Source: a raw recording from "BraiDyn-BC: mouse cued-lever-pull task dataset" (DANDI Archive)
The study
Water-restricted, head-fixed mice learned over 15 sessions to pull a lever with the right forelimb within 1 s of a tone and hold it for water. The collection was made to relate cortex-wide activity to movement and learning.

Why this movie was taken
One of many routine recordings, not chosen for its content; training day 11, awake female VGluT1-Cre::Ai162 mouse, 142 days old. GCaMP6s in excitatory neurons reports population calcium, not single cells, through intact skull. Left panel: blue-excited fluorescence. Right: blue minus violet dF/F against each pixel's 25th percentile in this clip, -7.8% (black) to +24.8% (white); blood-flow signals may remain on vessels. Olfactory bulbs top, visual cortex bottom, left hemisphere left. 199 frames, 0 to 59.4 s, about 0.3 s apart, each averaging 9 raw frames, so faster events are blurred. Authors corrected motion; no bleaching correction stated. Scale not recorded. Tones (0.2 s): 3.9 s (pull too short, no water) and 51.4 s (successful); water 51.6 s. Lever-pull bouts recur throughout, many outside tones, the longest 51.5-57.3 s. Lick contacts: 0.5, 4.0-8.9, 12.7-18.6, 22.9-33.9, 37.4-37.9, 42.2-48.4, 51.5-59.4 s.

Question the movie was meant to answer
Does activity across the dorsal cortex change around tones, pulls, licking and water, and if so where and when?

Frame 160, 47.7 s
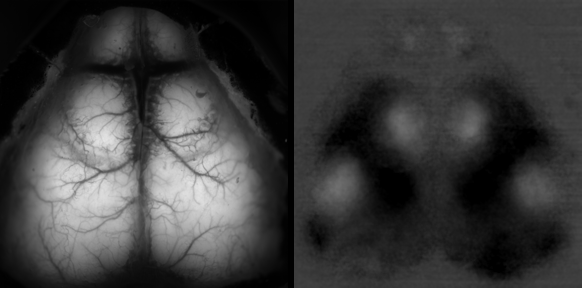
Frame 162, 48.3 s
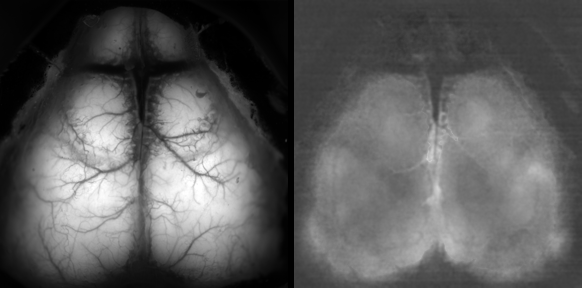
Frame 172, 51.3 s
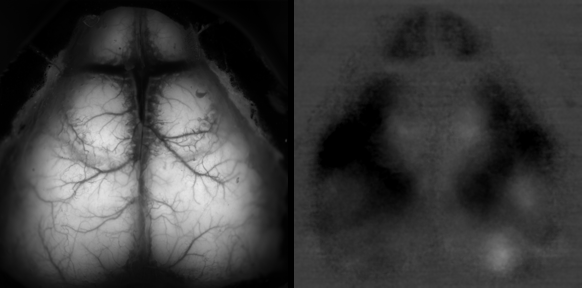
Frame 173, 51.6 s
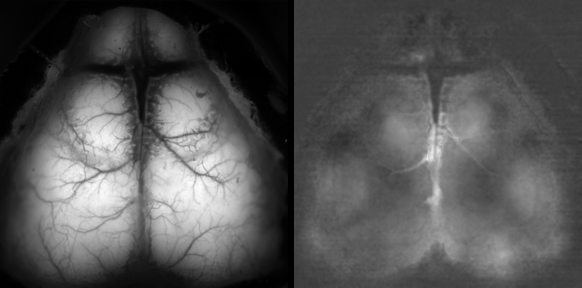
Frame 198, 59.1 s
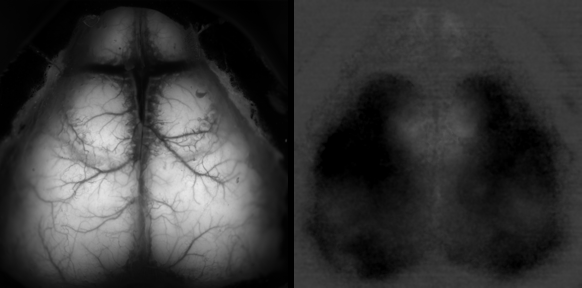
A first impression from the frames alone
Troughs change shape before a pull: medial frontal cortex is spared or raised while the rest is still suppressed. Seen: in the last frames before several pulls, medial frontal cortex stands at or above baseline inside a deep trough: 21.9 s (pull 22.3), 37.2 s (37.4), 47.7 s (48.1), 51.3 s (51.5) and 59.1 s (59.2). Earlier in two of these quiet periods, at 21.0 and 50.7 s, the suppression is more uniform or extends further into medial frontal cortex. Inference: release of medial frontal cortex from suppression may be a preparatory state that precedes self-initiated pulls and, at 51.3 s, the cued one. This goes beyond medial-first recovery at pull onset. Caveats: each frame averages about 0.3 s, so the 37.2, 51.3 and 59.1 s frames may include the first movement; 21.9 and 47.7 s are cleaner. It may instead be whisking or arousal before movement.

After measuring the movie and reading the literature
Frontal midline spared in troughs, pull or not
In mice, the front-middle part of the cortex sometimes stays bright while the rest dims, but in six one-minute clips a pull followed such dim spells about as often as dim spells without it, so there is no good evidence that it prepares a pull.

First, what could not be tested. Frames average 0.3 s and no video or violet channel was available, so whether medial frontal cortex rises before any movement is unknown. The clip itself is a poor test: 15 of 17 dim spells end at a pull.

When this mouse goes quiet, calcium signal falls several percent across dorsal cortex, then rebounds. In 5 of 5 quoted frames medial frontal cortex stands well above lateral and parietal cortex, and in 4 of 5 above baseline. It is far above noise. But using only frames that end before the pull, 5 of 19 isolated pulls show it; for the 37.4 and 59.2 s pulls the preceding frame is suppressed there too, so averaging could have made those two cases. At 47.1 s medial frontal cortex was already bright while the rest was still falling, so that is not a late release.

Does it announce a pull? Across six movies from four mice, a pull followed 23 of 47 dim spells with medial frontal sparing and 22 of 42 without. In the last low frame of a rebound, the medial frontal advantage was 0.61 sd with a pull (n=42) and 0.53 without (n=30); the interval, -0.18 to 0.34, leaves room for a modest effect.

Some measurements point the other way. Medial frontal signal was above baseline in 34 of 42 rebounds with a pull and 17 of 30 without (p=0.036), falling to p=0.11 within movies. Sparing is enriched in low frames just before pulls (shift p=0.004). And 29 of 30 no-pull rebounds come from three movies that hold only 11 rebounds with pulls.

My reading is that medial frontal cortex fluctuates as a bilateral unit (left-right r 0.81-0.98 away from pulls in 6 of 6 movies), partly separately from lateral cortex, whether or not a pull follows. Its 0.3 s lead is clear in three clips of this one mouse and in none of the three other mice. Covariation with the midline vein (r 0.29-0.70) keeps some vascular or scattered-light contribution possible, and the baseline choice makes this low-range region look spared. Cause and mechanism are untested.

The data paper does not report it in the passages read. The nearest paper opened, PMC9671502, describes a suppressed phase before self-initiated lever pulls; only the medial frontal shape inside the trough is left as new. I give pull or movement preparation about one in eight.

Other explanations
(a) Pull-specific preparation in medial frontal cortex: about 12%. For: frame-level enrichment, 34/42 vs 17/30, and a rise starting in the frame before the 51.4 s tone. Against: dim spells with sparing are not followed by pulls more often, 23/47 vs 22/42; 5 of 19 cleanly timed pulls; no excess over a lead/lag model of rest in this clip (0.10, p=0.42), a weak test because it uses future frames.

(b) Onset of any movement, with MF first: open. Overlaps the favoured account in this mouse (lead in 3 of 3 of its clips) but the lead is absent in the other 3 mice. Needs video.

(c) Frame averaging: can produce the 37.2 and 59.1 s cases, where the preceding frame is uniform. Cannot produce 21.9 or 47.7 s.

(d) Vascular, motion or scatter residue: about 10% as main cause. For: MF-vein covariation r 0.29-0.70, vein bright at pull onset (f173, f199). Against: vein at -1.1 when MF is 4.7 at f160; blobs about 30 px off the midline. Raw blue shows the split (MF +5.6, rest -0.4), but raw blue is not blood-corrected, so it only excludes the subtraction as the source. Violet was not available.

(e) Baseline choice: the per-pixel 25th percentile and MF's smaller range (sd 4.2 vs 7.3) make it look shallower in troughs. It explains some 'sparing', not MF rising while rest falls at 47.1 s.

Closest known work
Nearest: PMC9671502 (Mitelut 2022; opened, passages). Same: wide-field calcium imaging of self-initiated lever pulls, with a negative phase before the pull and a warning that repeated recent pulls create oscillations. Left as new: only the shape, medial frontal cortex above baseline inside some troughs, which the passages read do not describe.

PMC10120783 (West 2023 preprint; opened, passages): before spontaneous walking, activation and connectivity ramp up in all regions but anterior M2. Differs: walking, connectivity, no troughs.

PMC10592480 (2023; opened, passages): anterior lateral frontal cortex fluctuates out of step with posterior cortex at rest. Differs: different frontal region, no pulls.

PMC8285666 (Esmaeili 2021; opened, passages): orofacial cortex suppressed, then motor areas raised, before a delayed lick. Differs: whisker-cued task.

PMC12871110 (2026 preprint; opened, passages): cortical motifs around forepaw movement in Shank3 mice. Differs: this split not described in passages read.

Not opened: PMC6510533 (abstract: bilateral fluctuations involve all areas, most of all those near the midline).

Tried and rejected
Circular shift of pull times on MF minus rest, p=0.01 in this clip: rejected as evidence for pulls because 15 of 17 troughs here end at a pull.
A check rebound comparison (38 vs 41): replaced by a check because 6 main-clip rebounds touching a pull were ambiguous.
Midline/retrosplenial network reading: dropped, weak in 4 of 6 movies.
General 0.3 s lead: narrowed to this mouse.
Lead/lag residual positive in rec_16130807 (4.39, p=0.006): only 1 of its 5 pulls had a low last frame, so it does not concern troughs.
Vein artefact: not rejected in general, only for f160.
Searches on mouse default-mode and co-activation networks gave no closer paper.

